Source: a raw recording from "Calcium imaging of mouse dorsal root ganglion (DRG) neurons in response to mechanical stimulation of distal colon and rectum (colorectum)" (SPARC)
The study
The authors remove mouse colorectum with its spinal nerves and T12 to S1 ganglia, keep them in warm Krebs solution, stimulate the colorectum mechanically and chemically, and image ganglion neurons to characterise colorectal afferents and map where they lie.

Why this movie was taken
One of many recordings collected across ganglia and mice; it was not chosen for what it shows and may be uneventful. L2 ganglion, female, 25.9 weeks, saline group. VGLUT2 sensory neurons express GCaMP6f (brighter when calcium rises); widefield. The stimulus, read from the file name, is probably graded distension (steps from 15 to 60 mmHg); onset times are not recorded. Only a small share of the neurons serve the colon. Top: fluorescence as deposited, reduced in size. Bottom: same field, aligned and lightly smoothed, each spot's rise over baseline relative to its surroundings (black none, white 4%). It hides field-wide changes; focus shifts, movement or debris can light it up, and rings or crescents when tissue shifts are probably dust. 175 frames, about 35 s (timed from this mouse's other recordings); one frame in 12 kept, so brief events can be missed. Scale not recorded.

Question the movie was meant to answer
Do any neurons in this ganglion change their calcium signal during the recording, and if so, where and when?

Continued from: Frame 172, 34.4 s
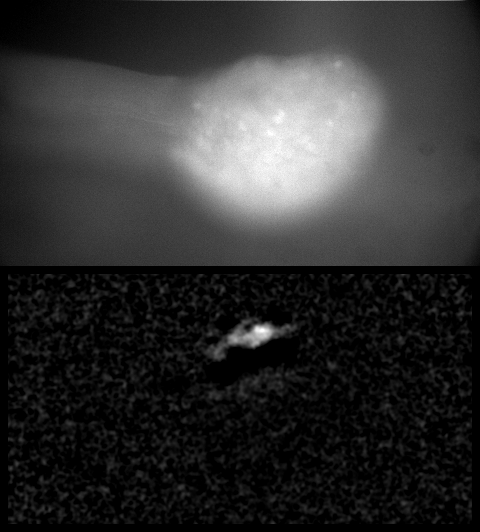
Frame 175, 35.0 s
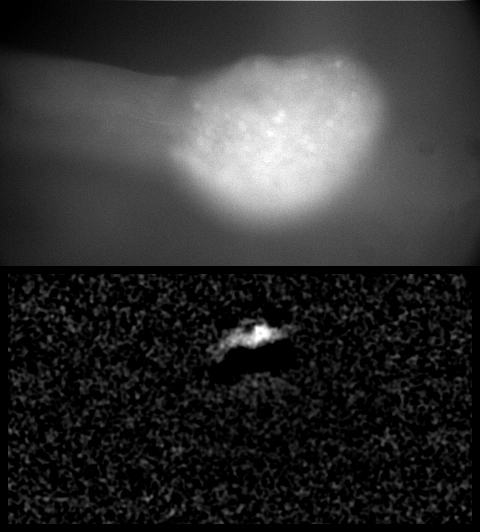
The ganglion ends the recording with its notch-side margin still in the edge-bright form, so the candidate afferent there is never separated from movement. The marginal signal holds from 34.4 s, and its core broadens modestly by 34.8 s. At 35.0 s the core is a rounded body at the map's limit, about the size of a soma or two, with the hollow beside it and the dark strip still wide. Noise rises across the whole map in this last frame, even over the bath, so the final sharpening may not be biological.

Calcium building up in one or two firing somata could give that rounded core, and its fixed place since about 27 s keeps this possible. The hollow, strip and inner haze are better explained by displaced tissue. The one neuron that probably did respond lies elsewhere, in the half away from the axon bundle. It flashed twice, at about 5.6 and 10.1 s, and has stayed quiet since. A colorectal afferent at this margin, or weak, brief firing elsewhere, cannot be excluded, and without onset times nothing can be tied to a distension step.

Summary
Mechanically gated channels in colorectal nerve endings generally turn gut stretch into spikes. Spikes invading the ganglion soma admit calcium, which brightens GCaMP6f. This L2 ganglion glowed with steady bright somata throughout, but resting brightness does not show firing.

One neuron, in the half of the ganglion away from the axon bundle, probably fired twice. A soma-sized spot flashed at 5.4 to 6.0 s (about 1.5%) and again in the same place at 9.9 to 10.7 s (about 2.5%), then stayed quiet.

The largest change was at the notch-side margin. A patch at 0.0 s faded by 0.4 s. From about 1 to 27 s a shoulder band (4.6, 11.3, 12.5 to 12.9, 17.7, 20.3, 25.7 s) alternated irregularly with a patch nearer the edge (8.9 to 9.7, 14.7, 16.1, 22.7 s), with near-blank maps between. From 27.2 s the edge patch grew, reached the map's 4% limit by 28.2 s, then waxed and waned to 35.0 s. Light lost from the strip beside it was comparable with the light gained, several percent each, so the surface here was probably deforming or changing focus. The whole ganglion moved little, and its movements did not match the margin's.

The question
Yes, probably one neuron changes its calcium signal: the cell in the half away from the axon bundle, at about 5.6 and 10.1 s. The spot is as wide as a resting soma, recurs in one place, rises and fades within a second, and is absent at other moments when the ganglion lies in nearly the same position and after larger jumps (13.6, 29.4 to 29.8 s). The second flash is the strongest isolated event in the ganglion interior and the first is weaker, so my confidence is moderate. The flashes are smaller and shorter than the single-spike signals, over 3% with recovery in 1 to 2 s, reported for mouse DRG somata (PMC6513768). Out-of-focus light may dilute them.

The compact core at the margin, strong from 28.2 s, is a weaker candidate. A resting soma lies there, but its brightening rises and fades with the displaced tissue, and the dark strip never refills to test it. The marks near the axon bundle from 19.7 to 27.2 s are probably dust or outlines. Near-blank maps at 15.5, 16.9 and 24.1 s argue against strong, lasting responses at those moments. Weak, field-wide or masked responses could be missed, and no change can be tied to a pressure step.

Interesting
1. The flashes come about 4.5 s apart, and published distension steps in a similar preparation last 5 s each (PMC6513768). An afferent giving a few spikes at two successive steps is possible, but so is spontaneous firing or a neuron serving another tissue; retrograde tracing from the distal colon finds cells mainly in L6, with far fewer in S1 and T13 to L1 (PMC11263295). My confidence in the link is low. Recording pressure with every frame, and repeating the series, would test it.

2. The margin changes from irregular reversals to a lasting edge-bright state after about 27 s. A second recording of this ganglion shows similar bands and patches there, so this stretch may be loosely held. I am fairly confident of deformation, not of its cause. A calcium-insensitive red marker, and a repeat with the nerve slackened, would test this.

3. The resting soma under the marginal core gains contrast with its surroundings after about 28 s and keeps it while the margin waxes and wanes. Better focus or sustained calcium could do this; my confidence in calcium is low. Repeated distension with and without tetrodotoxin on the nerve, with focus stacks, would separate them.

